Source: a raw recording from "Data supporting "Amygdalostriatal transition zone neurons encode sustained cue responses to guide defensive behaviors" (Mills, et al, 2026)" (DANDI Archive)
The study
The amygdalostriatal transition zone (ASt) lies between the amygdala and the tail of the striatum. The authors image ASt neurons expressing Drd1a or Drd2 in freely moving mice hearing a reward tone and a shock tone, and ask how these cells represent such cues and how this relates to defensive behaviour.

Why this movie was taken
The collection compares trained mice with unpaired controls. This is imaged trial 26 of 30 from a control, male Drd2-Cre mouse J634: the control counterpart of the shock tone, which predicts nothing. Head-mounted one-photon Miniscope; the calcium indicator (unnamed) brightens when a neuron is active. Left: fluorescence, mostly out-of-focus glow. Right: change from each pixel's baseline (30th percentile of the clip), smoothed over space and 3 frames, diffuse background subtracted; active cells are bright spots, paired light and dark edges residual motion. Motion-corrected by the authors; two raw frames averaged per frame, about 0.13 s apart; 0 to 21.07 s; fixed contrast; no spatial scale. Tone starts at 8.8 s (nominally 10 s); shock or reward deliveries are not logged. Mouse in reward port 1.0-2.6, 8.0-9.4 and 17.0-17.7 s; faster movement around 0-1, 4-5, 6-8, 10.5-15, 16-17 and 18-19 s.

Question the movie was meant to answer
Does the activity of Drd2 ASt neurons change around an unpaired tone, or with movement or port visits, and if so where and when?

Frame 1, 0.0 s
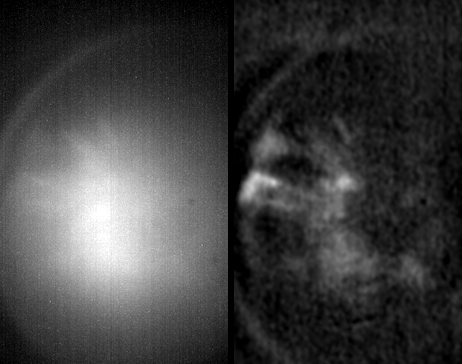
The cells here are Drd2-expressing neurons of the amygdalostriatal transition zone, probably mostly GABAergic spiny projection neurons like those of the neighbouring striatum. In striatum, such cells sit near a hyperpolarised resting potential and fire when convergent excitatory input drives them together; in the adjoining ventral tail striatum, indirect-pathway cells receive auditory and insular cortex, thalamus and amygdala (PMC9897731). Dopamine acting on Gi-coupled D2 receptors generally lowers excitability, but many spiny cells in this zone also carry D1 receptors (PMC12682267), so its net effect here is uncertain. Spiking opens voltage-gated calcium channels, so the indicator reports firing, with a decay slower than the spikes themselves. In this control mouse the tone predicts nothing, so the trial tests whether sound alone, movement or port visits can recruit these cells without a learned threat.

The mouse is moving and about one second from entering the reward port, well before the tone. Fluorescence is already above its low level in a few places: strongest in a bent patch near the lens margin, weaker in a compact spot nearer the middle, with broad faint signal below it. The compact spot could be an active neuron. The bent patch is less certain, because it borders dark regions and the lens rim also shows faintly, as brain displacement would produce. The broad signal probably mixes out-of-focus cells and neuropil. Whether any of it is calcium depends on how it rises and decays.

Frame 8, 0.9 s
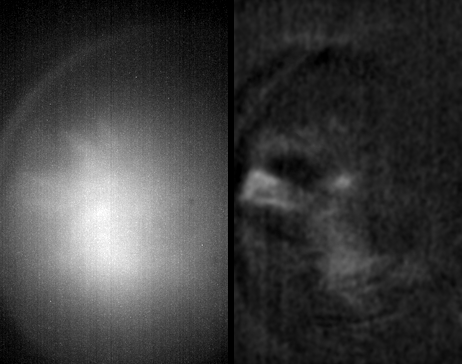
The Drd2 neuron candidate near the middle probably still holds raised calcium from firing that began before the clip. The compact spot stays in place and keeps nearly all its contrast against its surroundings until about 0.8 s, without a new rise, then weakens at about 0.9 s. That last drop coincides with the start of a dimming over the whole view, so it cannot be read as calcium clearance alone. The broad signal below it also weakens, and the faint patches at its far side and near the lens margin nearly disappear. A shared drop in local input could quiet several cells and their neuropil together, but changing light or brain position explains a field-wide decline more simply, so it is no good evidence for a coordinated network response.

The bent patch fades too but keeps straight edges beside a persistent dark region, which favours displaced tissue or a vessel border over a cell body. No cell visibly switches on as the mouse moves toward the port, so this movement brings no clear new recruitment.

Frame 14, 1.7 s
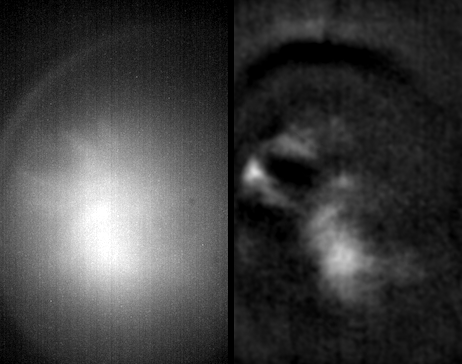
The deep Drd2 neurons give no convincing group response about 0.6 s after the mouse enters the port. The broad deep signal first keeps fading, then climbs steeply from about 1.6 s into an elongated patch with no resolvable cell bodies. Convergent cortical, thalamic or amygdalar input could make many cells fire together, but light over the whole view, including beyond the lens edge, jumps by about 8% within 0.13 s at the same moment, and it had fallen by nearly as much at about 1.0 s. The patch lies over the brightest part of the raw glow, where such a change leaves the largest residue, and a dark arc deepens inside the lens rim. A shared change in light, perhaps with some focus or position change, therefore explains the rise better than calcium entry.

The compact candidate neuron dims a little further, then stays weak, so it does not clearly join in. The bent patch narrows to a point as its dark neighbour deepens before the broad rise begins, which strengthens the case for displaced tissue there.

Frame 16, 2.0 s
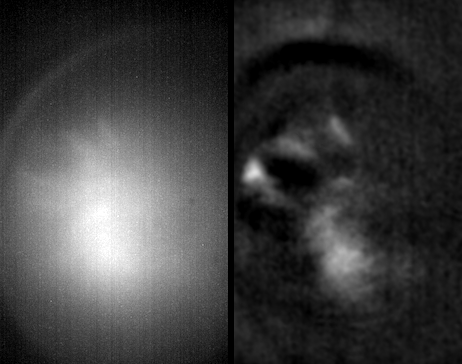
One structure brightens on its own while the mouse is still in the port. A narrow streak, between the middle of the field and the lens rim, is barely visible at first, then brightens and sharpens over about 0.3 s. It keeps rising as the broad signal falls, so a field-wide light change cannot explain all of it. It could be calcium entering a Drd2 neuron or part of its dendrites as it starts firing. However, it is straight, it lies on a structure that is already bright in the resting glow, and the tissue beside it darkens slightly, so a shifting vessel edge remains possible. A slow decay in place would favour firing.

The broad deep signal peaks near 1.9 s and then drops clearly within one frame, together with the raw glow, while the dark rim arc shrinks a little. Most calcium indicators decay more slowly than this, so the fall again fits a light or focus change. The compact candidate neuron stays faint, so port occupancy has not recruited it.

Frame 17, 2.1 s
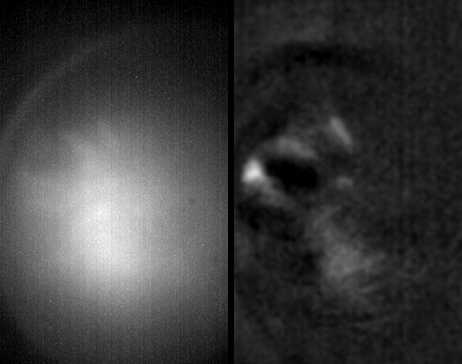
The broad signal over the deep Drd2 neurons collapses too fast to be ordinary calcium clearance. It loses roughly half its strength in 0.13 s, and the three-frame smoothing means the true fall may be sharper still. Pumps and exchangers, followed by calcium unbinding from the indicator, usually take several tenths of a second or longer to clear a burst. The dark rim arc fades and the glow of the whole view, inside and outside the lens, dims in the same step, so one shared change, most simply in light, probably drove all three.

The narrow streak keeps its place and nearly all its brightness through this fall, so its source is local: perhaps calcium lingering in a Drd2 neuron or its dendrites, perhaps a displaced vessel edge. The compact candidate neuron stays faint, and the bent patch and its dark neighbour persist. With the mouse still in the port, no cell clearly starts firing.

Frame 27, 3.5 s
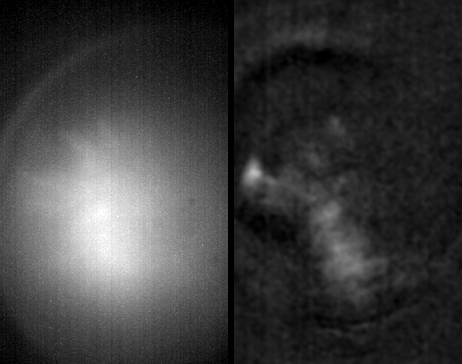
The tissue around the bent patch is probably settling back toward its resting position as the mouse leaves the port at 2.6 s. The dark region and the bright band bordering it fade together until both are nearly gone by 3.5 s, as expected for displaced tissue or a vessel edge rather than cells clearing calcium.

The narrow streak fades in place over about a second, slowly enough for calcium clearance from a Drd2 neuron or its dendrites. That modestly supports firing that began during the port visit, but it declines alongside the displaced pair, so shared motion remains possible.

The broad deep signal climbs again from about 2.5 s and then holds as the dark rim arc deepens, repeating the earlier coupling and so again favouring light or focus over group firing. At its upper end a rounder spot emerges by 3.5 s, possibly a neuron starting to fire, though one frame is thin evidence. The original compact candidate stays faint.

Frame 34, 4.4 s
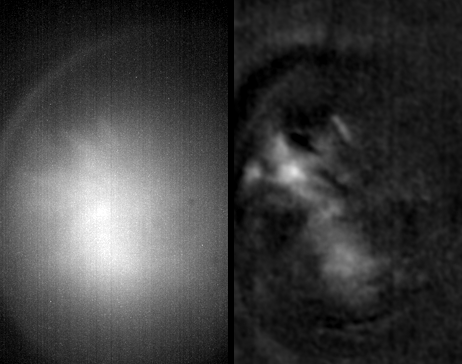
The brain is probably shifting under the lens as the mouse speeds up at about 4 s, and one Drd2 neuron may start firing at the same time. Between 3.7 and 4.0 s a dark region opens inside the lens rim beside a brightening band, and both strengthen to 4.4 s, as expected when a vessel or tissue border moves. Within that band a compact core keeps brightening for about half a second. Calcium building up during repeated spikes would do this, perhaps driven by movement-related cortical or thalamic input, but a slow decay after the dark region closes is needed to separate it from displacement.

The narrow streak sharpens from a diffuse spot in step with the dark region, so I now favour a shifting edge over the calcium reading given at 3.5 s. The spot nearest the lens margin dims gradually, which fits calcium clearance or the same shift. The rounder spot above the deep signal blurs without a further rise, so it gains no support as a firing neuron.

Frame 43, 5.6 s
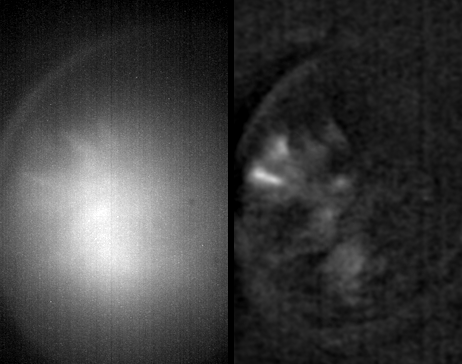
The tissue is probably settling into a new position as the faster movement ends around 5 s, and the case for a movement-driven Drd2 neuron in the bright band weakens. The compact core named at 4.4 s fades from about 4.5 s, largely in step with the closing dark region, and is no longer distinct by 5.3 s. It shows no clear slow calcium tail outlasting the displacement.

Nearer the lens margin, a blurred spot becomes a straight, bright streak between 5.2 and 5.6 s. Its line matches an edge that sharpens in the raw glow, so a vessel border shifting or coming into focus explains it better than a firing cell, despite its brightness.

A better neuronal event occurs nearer the middle, where the compact candidate of the first second brightens again in the same place. Its spot emerges by 5.1 s, is strongest at about 5.2-5.3 s and then begins to dim. The rise comes while the overall light is nearly steady, and recurrence at one site fits a Drd2 neuron firing a second brief burst as the mouse slows. A dark line crossed this area earlier, so motion remains possible. The broad deep signal falls with the rim arc, again favouring light or focus.

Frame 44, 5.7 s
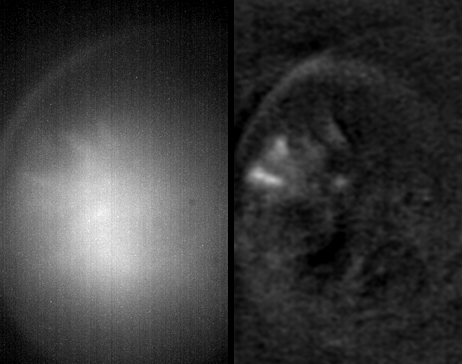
The deep Drd2 neurons are probably not being silenced here; the whole view seems to change at once. Within 0.13 s the broad deep signal collapses and an elongated dark patch replaces part of it, while the raw glow dims and the lens rim, where no cell would produce an arc, brightens. Inhibition could stop spiking this quickly, but bound calcium would still leave the indicator more slowly. Spiny projection neurons also usually fire little at rest, leaving little signal to lose. A shift in focus, brain position or illumination fits better, and it occurs between the two logged bouts of faster movement, so a small head adjustment is possible.

The small spot nearer the middle stays in place and dims only slightly, so its source is local. That keeps it as a candidate for a Drd2 neuron clearing calcium after a brief burst. The straight streak near the lens margin also persists, slightly blunted, which adds nothing to the case for firing. No cell clearly switches on.

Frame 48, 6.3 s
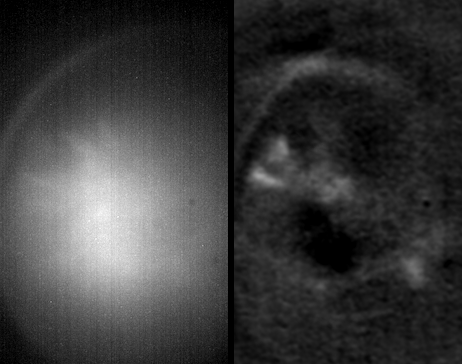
A Drd2 neuron may be starting to fire as faster movement begins at about 6 s. Far from the earlier streaks, toward the opposite side of the field, a spot is barely visible at 6.1 s and clear by 6.3 s. Calcium entering during a short burst could rise this fast, perhaps driven by movement-related cortical or thalamic input. The spot lacks a strong dark partner, unlike the displaced edges, but a small dark area lies beside it, so motion remains possible. A slow decay in place would support firing.

The candidate neuron nearer the middle keeps its contrast against its immediate surroundings to about 5.9 s and has lost part of it by 6.3 s, as clearing calcium would after the burst near 5.2 s. A broad, mottled patch meanwhile spreads around it, bordering the dark deep region; this is better explained by shifting tissue or changing neuropil glow than by that one cell. The dark region expands sharply by 5.9 s, then shrinks slightly, while the lens rim brightens beside a deepening dark band. This again fits displacement, light or focus better than inhibition. The streak near the lens margin thins and dims.

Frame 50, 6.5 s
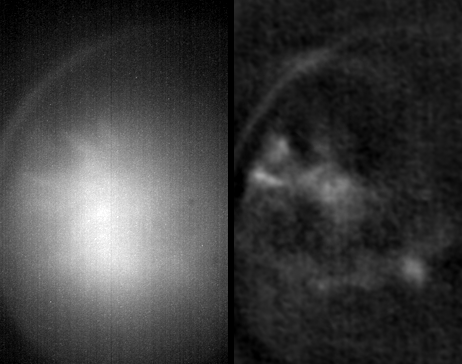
The Drd2 neuron candidate on the far side of the field gains support. Its spot brightens to 6.4 s, then holds nearly all its strength at 6.5 s and becomes rounder, while the small dark area beside it fades into a diffuse shadow. A displaced edge should weaken along with its dark partner, whereas calcium from a burst of spikes would stay in the cell body. The spot also persists as the whole view changes, so its source is local. If this is firing, it falls within the faster movement and more than 2 s before the tone, but one event cannot establish a link to movement, and the decay is still to come.

The dark deep region mostly refills within 0.13 s as the raw glow brightens and the lens rim signal thins. This reverses the 5.7 s collapse, again favouring focus, position or illumination over inhibition and rebound firing. The mottled patch nearer the middle brightens and spreads toward the refilling region, so that gain probably shares the same cause.

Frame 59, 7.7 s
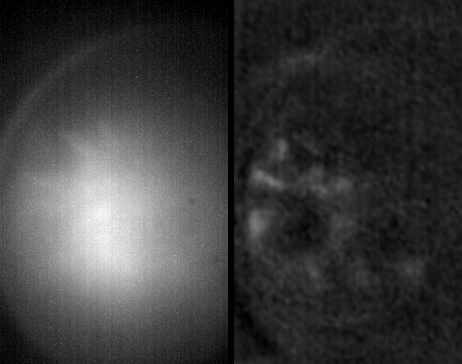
The Drd2 neuron candidate on the far side passes the decay test set earlier. Its spot stays bright to 6.7 s, drops by about 7.2 s, then lingers faintly in place to 7.7 s. A short burst followed by calcium extrusion and release from the indicator would look like this. Much of the field also fades, so this is support rather than proof.

A second Drd2 neuron may now be starting to fire. A rounded spot beside the lens margin is absent at 7.3 s, faint at 7.5 s and clear by 7.7 s. It rises while its surroundings dim and the neighbouring dark region shallows, which argues against a shared light change or a simple displaced pair. It comes late in the movement, about 0.3 s before port entry and over 1 s before the tone, so approach-related input is possible, and the tone cannot be the cause.

The dark deep region becomes compact at 6.9 s, then fades along with the glow curving around it, again favouring tissue shift or focus over inhibition.

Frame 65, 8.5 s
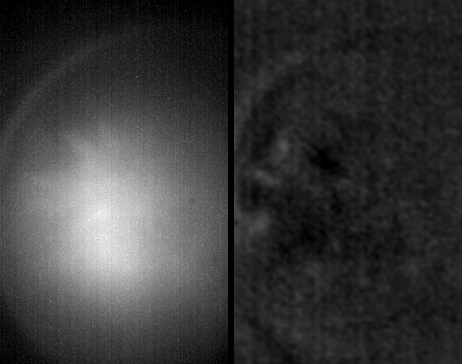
The Drd2 neuron candidate beside the lens margin probably stops firing around port entry at 8.0 s, and no other cell clearly switches on before the tone. Its spot stays bright to about 8.0 s, then fades in place over roughly half a second, slow enough for calcium extrusion and release from the indicator. However, the spot also broadens as the neighbouring streak and mottled patch fade, so this only modestly supports firing. The far-side candidate's faint remnant is almost gone by 8.3 s, consistent with completed clearance.

Nearer the middle, a dark spot opens from about 8.0 s and deepens to 8.5 s. Inhibition is an unlikely cause, because quiet spiny projection neurons have little calcium signal to lose. A shifting vessel or focus change fits better, as a dark arc also appears inside the lens rim by 8.4 s. This time the arc appears as the raw glow dims, so its earlier pairing with brightening deep signal is not fixed, and more than one kind of shift is probably involved.

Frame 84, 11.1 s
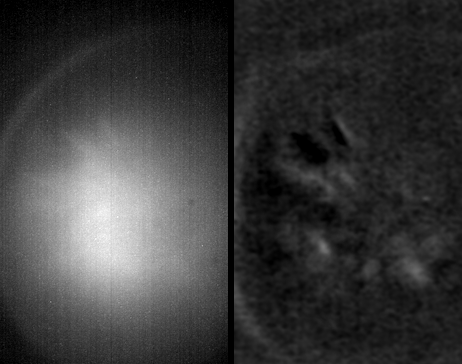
Several Drd2 neurons may be starting to fire together about half a second into the movement that begins at 10.5 s, rather than at tone onset. Between 10.7 and 11.1 s, a compact spot appears in the deep region, with a fainter round one and a broader one toward the far side. The far-side spot lies exactly where the candidate of 6.3-7.2 s lay, so one neuron is probably being recruited a second time during movement. Movement-related cortical or thalamic input could drive such a rise. The dark patch nearer the middle sharpens in the same step, beside a slit with a bright edge that marks displaced tissue, but the far-side and compact deep spots brighten far more than the small tissue movement would produce there. Their decay is still to come.

Tone onset itself recruits little. One faint spot rises at 8.8-8.9 s, keeps its contrast against its surroundings to about 9.9 s and has lost most of it by 10.4 s. A brief burst to sound could do this, but the light of the whole view also flickers up by about 5% for one frame as the tone starts, the spot is strongest only around 9.5 s, and it lies on bright resting tissue where a slight shift could match the rise. Between 9.9 and 10.7 s no cell clearly switches on.

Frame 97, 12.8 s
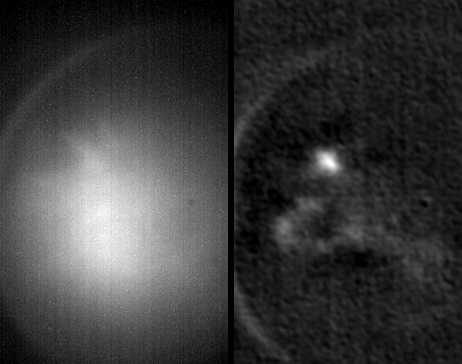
One Drd2 neuron probably fires strongly late in this interval, about 4 s after tone onset and well into the movement. A compact, rounded spot near the middle, absent at 12.5 s, is the brightest signal in the movie by 12.8 s, and the raw glow more than doubles its local contrast there. A burst of spikes could load calcium this fast. The spot overlaps the edge of the dark patch, which vanishes with its neighbouring slit in the same step, while a dark band opens in the deep region and the rim sharpens, so some tissue shift occurs. That shift is far too small to create a rise of this size from the structure already present, although a slow decay in place is still needed.

The candidates from 11.1 s fare better. The far-side and compact deep spots fade in place over more than a second while the dark patch stays fairly stable, as clearing calcium would, though the fainter round spot is lost by about 11.9 s. Another deep spot, nearer the lens margin, builds gradually from 11.3 to 12.5 s, perhaps sustained firing, so recruitment looks staggered rather than synchronous.

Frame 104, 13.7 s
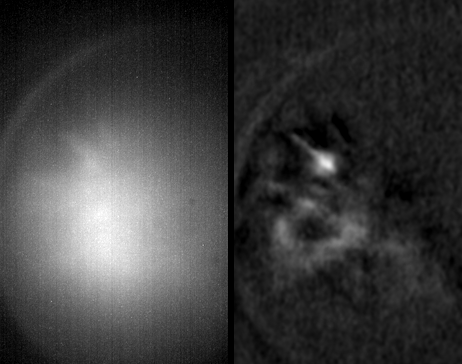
The bright Drd2 neuron near the middle probably did fire a burst, and calcium is now starting to clear from it. Its spot brightens further to a plateau at about 12.9-13.3 s, then dims gradually in place to 13.7 s. It stays strong while the lens rim fades and the dark band in the deep region breaks up, so it does not follow the tissue shift. The mouse is still moving, more than 4 s after tone onset, so a movement-related drive is at least as plausible as a late sound response.

From 13.3 s a thin straight streak grows out of the spot. A dendrite filling with calcium is possible, but dark slits deepen alongside and the streak strengthens as the cell dims and the view nears its largest displacement, so a displaced vessel-like edge is likelier.

In the deep region, patches brighten gradually into a ring around a dark centre. Its side nearest the lens margin is the spot that built up from 11.3 s, which therefore remains active. The whole ring is much wider than one neuron's spot, so the rest probably reflects several cells or neuropil, perhaps around a vessel, though a focus change could contribute.

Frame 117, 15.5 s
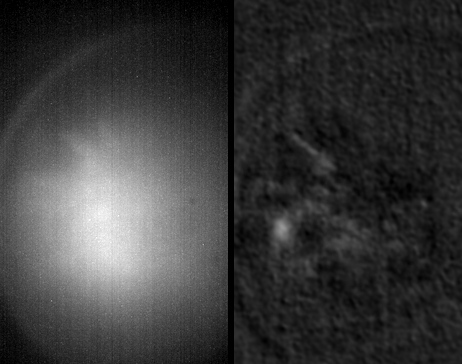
The bright Drd2 neuron near the middle completes the slow decay expected after a burst. Its spot dims steadily in place with a time constant of about 0.9 s, to a faint remnant by 15.2-15.5 s, consistent with pumps clearing calcium and the indicator releasing it. The dark slits fade too, so settling tissue may contribute slightly, but this remains the movie's best-supported burst. Its decline begins before movement ends at 15.0 s, so the firing does not simply track movement.

The thin streak weakens only a little while the spot loses most of its signal. A thin dendrite usually clears calcium at least as fast as its soma, so this further favours a vessel edge.

The deep ring separates into parts with different timing. Its side nearest the lens margin, already active since about 11.3 s, tightens into a compact spot, brightens to about 14.8 s and dims only modestly by 15.5 s, while the rest fades. That spot is probably a second Drd2 neuron with prolonged firing, whereas the fading remainder could be neuropil, other cells or focus change.

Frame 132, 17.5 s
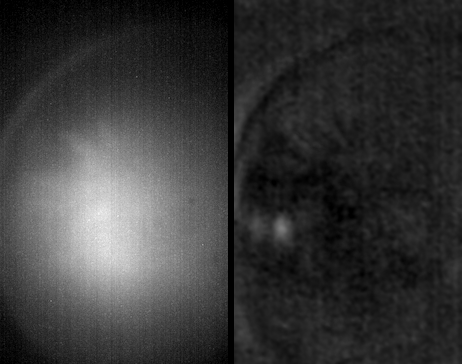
Two neighbouring Drd2 neurons in the deep region probably fire with separate timing. The compact cell noted at 15.5 s stays bright to about 16.5 s, longer than one brief burst usually lasts, so spiking probably continues before its slow dimming to 17.5 s. A second rounded spot, between it and the lens margin, is absent at 15.7 s, faint at 16.1 s and clear by 16.5 s, then fades gradually in place, as clearing calcium would. It occupies the site of the candidate beside the lens margin that brightened at 7.7-8.0 s, so the same neuron has probably fired again. Both of its rises begin late in an approach, during fast movement and just under a second before port entry (7.3 and 16.0 s against entries at 8.0 and 17.0 s), so input linked to movement or approach is plausible and port entry itself is not the trigger. No such rise preceded the entry at 1.0 s. In the adjoining ventral tail striatum, some indirect-pathway cells are active at movement onset (PMC9897731).

The two cells' different time courses argue against scattered light from one source or a shared focus change. The thin streak vanishes by 16.1 s, while the earlier neuron's round remnant near the middle persists, as separate sources would behave. By 17.5 s a broad dark region and rim arc appear, probably from shift or focus, yet both spots remain.

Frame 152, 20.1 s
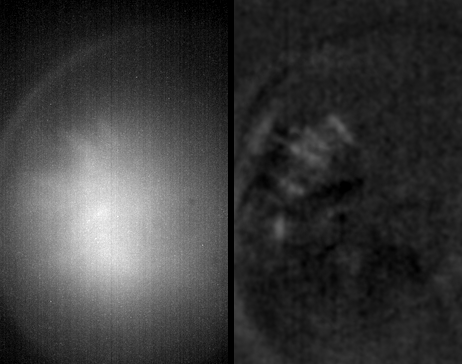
The longer-firing Drd2 neuron in the deep region probably keeps spiking at a declining rate. Its compact spot holds through port exit at 17.7 s and into the movement from 18 s, then dims gradually but remains at 20.1 s. Signal raised at this site since about 11.3 s, almost 9 s, is hard to explain by calcium clearance after one burst, and neither behavioural transition brings a clear step. The spot narrows at the end, so a focus change may add to the decline. Its neighbour fades to a faint remnant by about 18.4 s that lingers past 19 s, as expected if its spiking has nearly stopped and calcium is clearing.

The straight streak returns in its old position by 18.4 s with dark slits nearby, again favouring a vessel edge displaced during movement. It persists after movement ends, so the tissue may have settled differently. A mottled patch and a smaller spot brighten nearby by 19.7-20.1 s. New firing is possible, but the dark band beside them makes displacement at least as likely.

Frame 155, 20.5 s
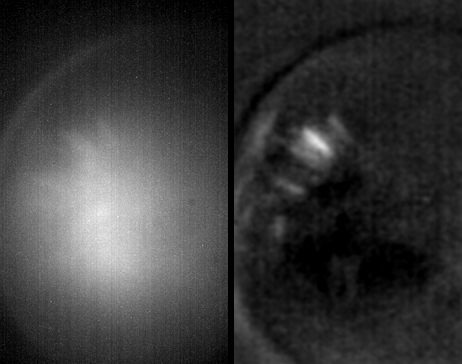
A Drd2 neuron within the mottled patch may be starting a burst, more than 11 s after tone onset and outside any logged fast movement or port visit. The patch brightens only modestly to 20.4 s, then a bright elongated core appears within 0.13 s, as abrupt calcium entry could produce. The deep region darkens and a dark rim arc appears mainly by 20.4 s, and both change little as the core rises, so that shift alone does not explain it. This makes firing more plausible than at 20.1 s. However, the core is straight, like the earlier vessel-like streaks, and the smaller spot nearby also sharpens into a streak, so displacement remains possible until a slow decay is seen.

The deep darkening accompanies a dimmer raw glow, again favouring focus or position over inhibition. The longer-firing deep neuron dims further but remains; because its surroundings dim too, this loss cannot be read as stopped spiking.

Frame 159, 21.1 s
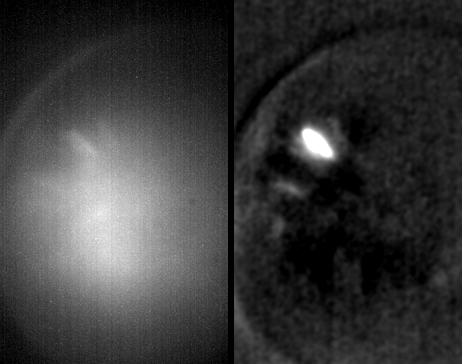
A Drd2 neuron, or a stretch of its dendrites, probably fires a strong burst. The elongated core named at 20.5 s reaches the display ceiling by 20.7 s and widens slightly by 20.8 s. The raw glow, which is not clipped there, roughly triples its local contrast by 20.8-20.9 s and falls back slightly in the last frame, so clearance may just be starting. Repeated spikes could load calcium this quickly. The gain is about ten times what a small tissue displacement would produce at this site, so displacement alone is now unlikely, and some of the darkening beside it may come from background subtraction. Still, the shape is elongated rather than round, as lens blur near the margin or a dendrite would give, and the clip ends before the decay. A bright structure coming into focus is not excluded.

The smaller streak nearby does not brighten with it, so the source is local. A faint spot is clearer by 20.8 s, farther out than the earlier far-side candidate and therefore a different source; it is too weak to call.

This is the movie's brightest event, about 12 s after tone onset and outside logged movement or port visits. Recruitment in this trial therefore looks sparse and staggered, with no clear tone response and only suggestive links to movement.

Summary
Drd2 neurons of the amygdalostriatal transition zone probably integrate cortical, thalamic and amygdalar input, as indirect-pathway cells of the adjoining tail striatum do (PMC9897731). Spiking admits calcium, which the indicator reports with a slow decay. Here, activity looks sparse and staggered, and several sites are active twice. A compact cell nearer the middle is bright at the start and again at 5.1-5.9 s. A far-side cell fires at 6.3-7.2 s and again near 11.1 s. A cell beside the lens margin is bright at 7.7-8.0 s and again at about 16.5 s. After tone onset (8.8 s), one faint spot appears and fades by about 10.4 s. A cell near the middle gives the best-supported burst, clear by 12.8 s, with a plateau near 13 s and a decay time constant of about 0.9 s. A deep cell is raised from about 11.3 s, peaks near 14.8 s and is still visible at 20 s. The brightest event starts at 20.5 s and is unfinished at the end. Deep-region collapses and refills follow changes in light over the whole view; rim arcs and many streaks probably reflect tissue shift or focus. None is good evidence of inhibition or group firing.

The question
The movie answers partly. No clear population response follows the tone: only one faint spot is timed to its onset, with a one-frame change in overall light and on tissue where a slight shift could match it. Several candidates brighten during movement: 6.3-6.5 s (far side), 7.3-8.0 s and 16.0-16.5 s (beside the lens margin), 11.1 s (deep region and far side) and 12.8 s (near the middle). Residual tissue movement is too small to produce these rises. However, no cell follows every movement bout, the middle cell dims before movement ends, and the brightest event, at 20.5-21.1 s, falls outside logged movement. No cell clearly switches on at port entry or exit; the 1.7 s rise matched a jump in overall light. The margin cell brightens just before two of the three entries. One trial cannot exclude weak responses, establish a movement link or show how training changes these cells.

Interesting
1. The margin cell fires twice at the same site, each rise starting 0.7-1.0 s before a port entry during fast movement, but not before the entry at 1.0 s. It could be driven by approach, by particular movements or by chance. High confidence that the source is one local site, low for the behavioural link. Aligning its extracted trace to port entries, speed and posture across all 30 trials would test this; the far-side cell, which also fires twice during movement, deserves the same test.

2. One deep cell stays raised for almost 9 s while its neighbour rises and falls. This could reflect prolonged excitatory drive to selected cells. Moderate confidence, because focus changes overlap. Two-photon imaging or electrophysiology could test for sustained spiking.

3. The final elongated event lies beside, and parallel to, the streak that extended from the middle cell at 13.7 s, and is centred well away from that cell. It is about ten times larger than a small displacement could give. It could be a bursting neuron stretched by lens blur, filling dendrites, or less likely a bright structure coming into focus. Moderate confidence in firing. Continued recording would show its decay; a calcium-independent reference fluorophore and vessel labelling would separate firing from displacement.

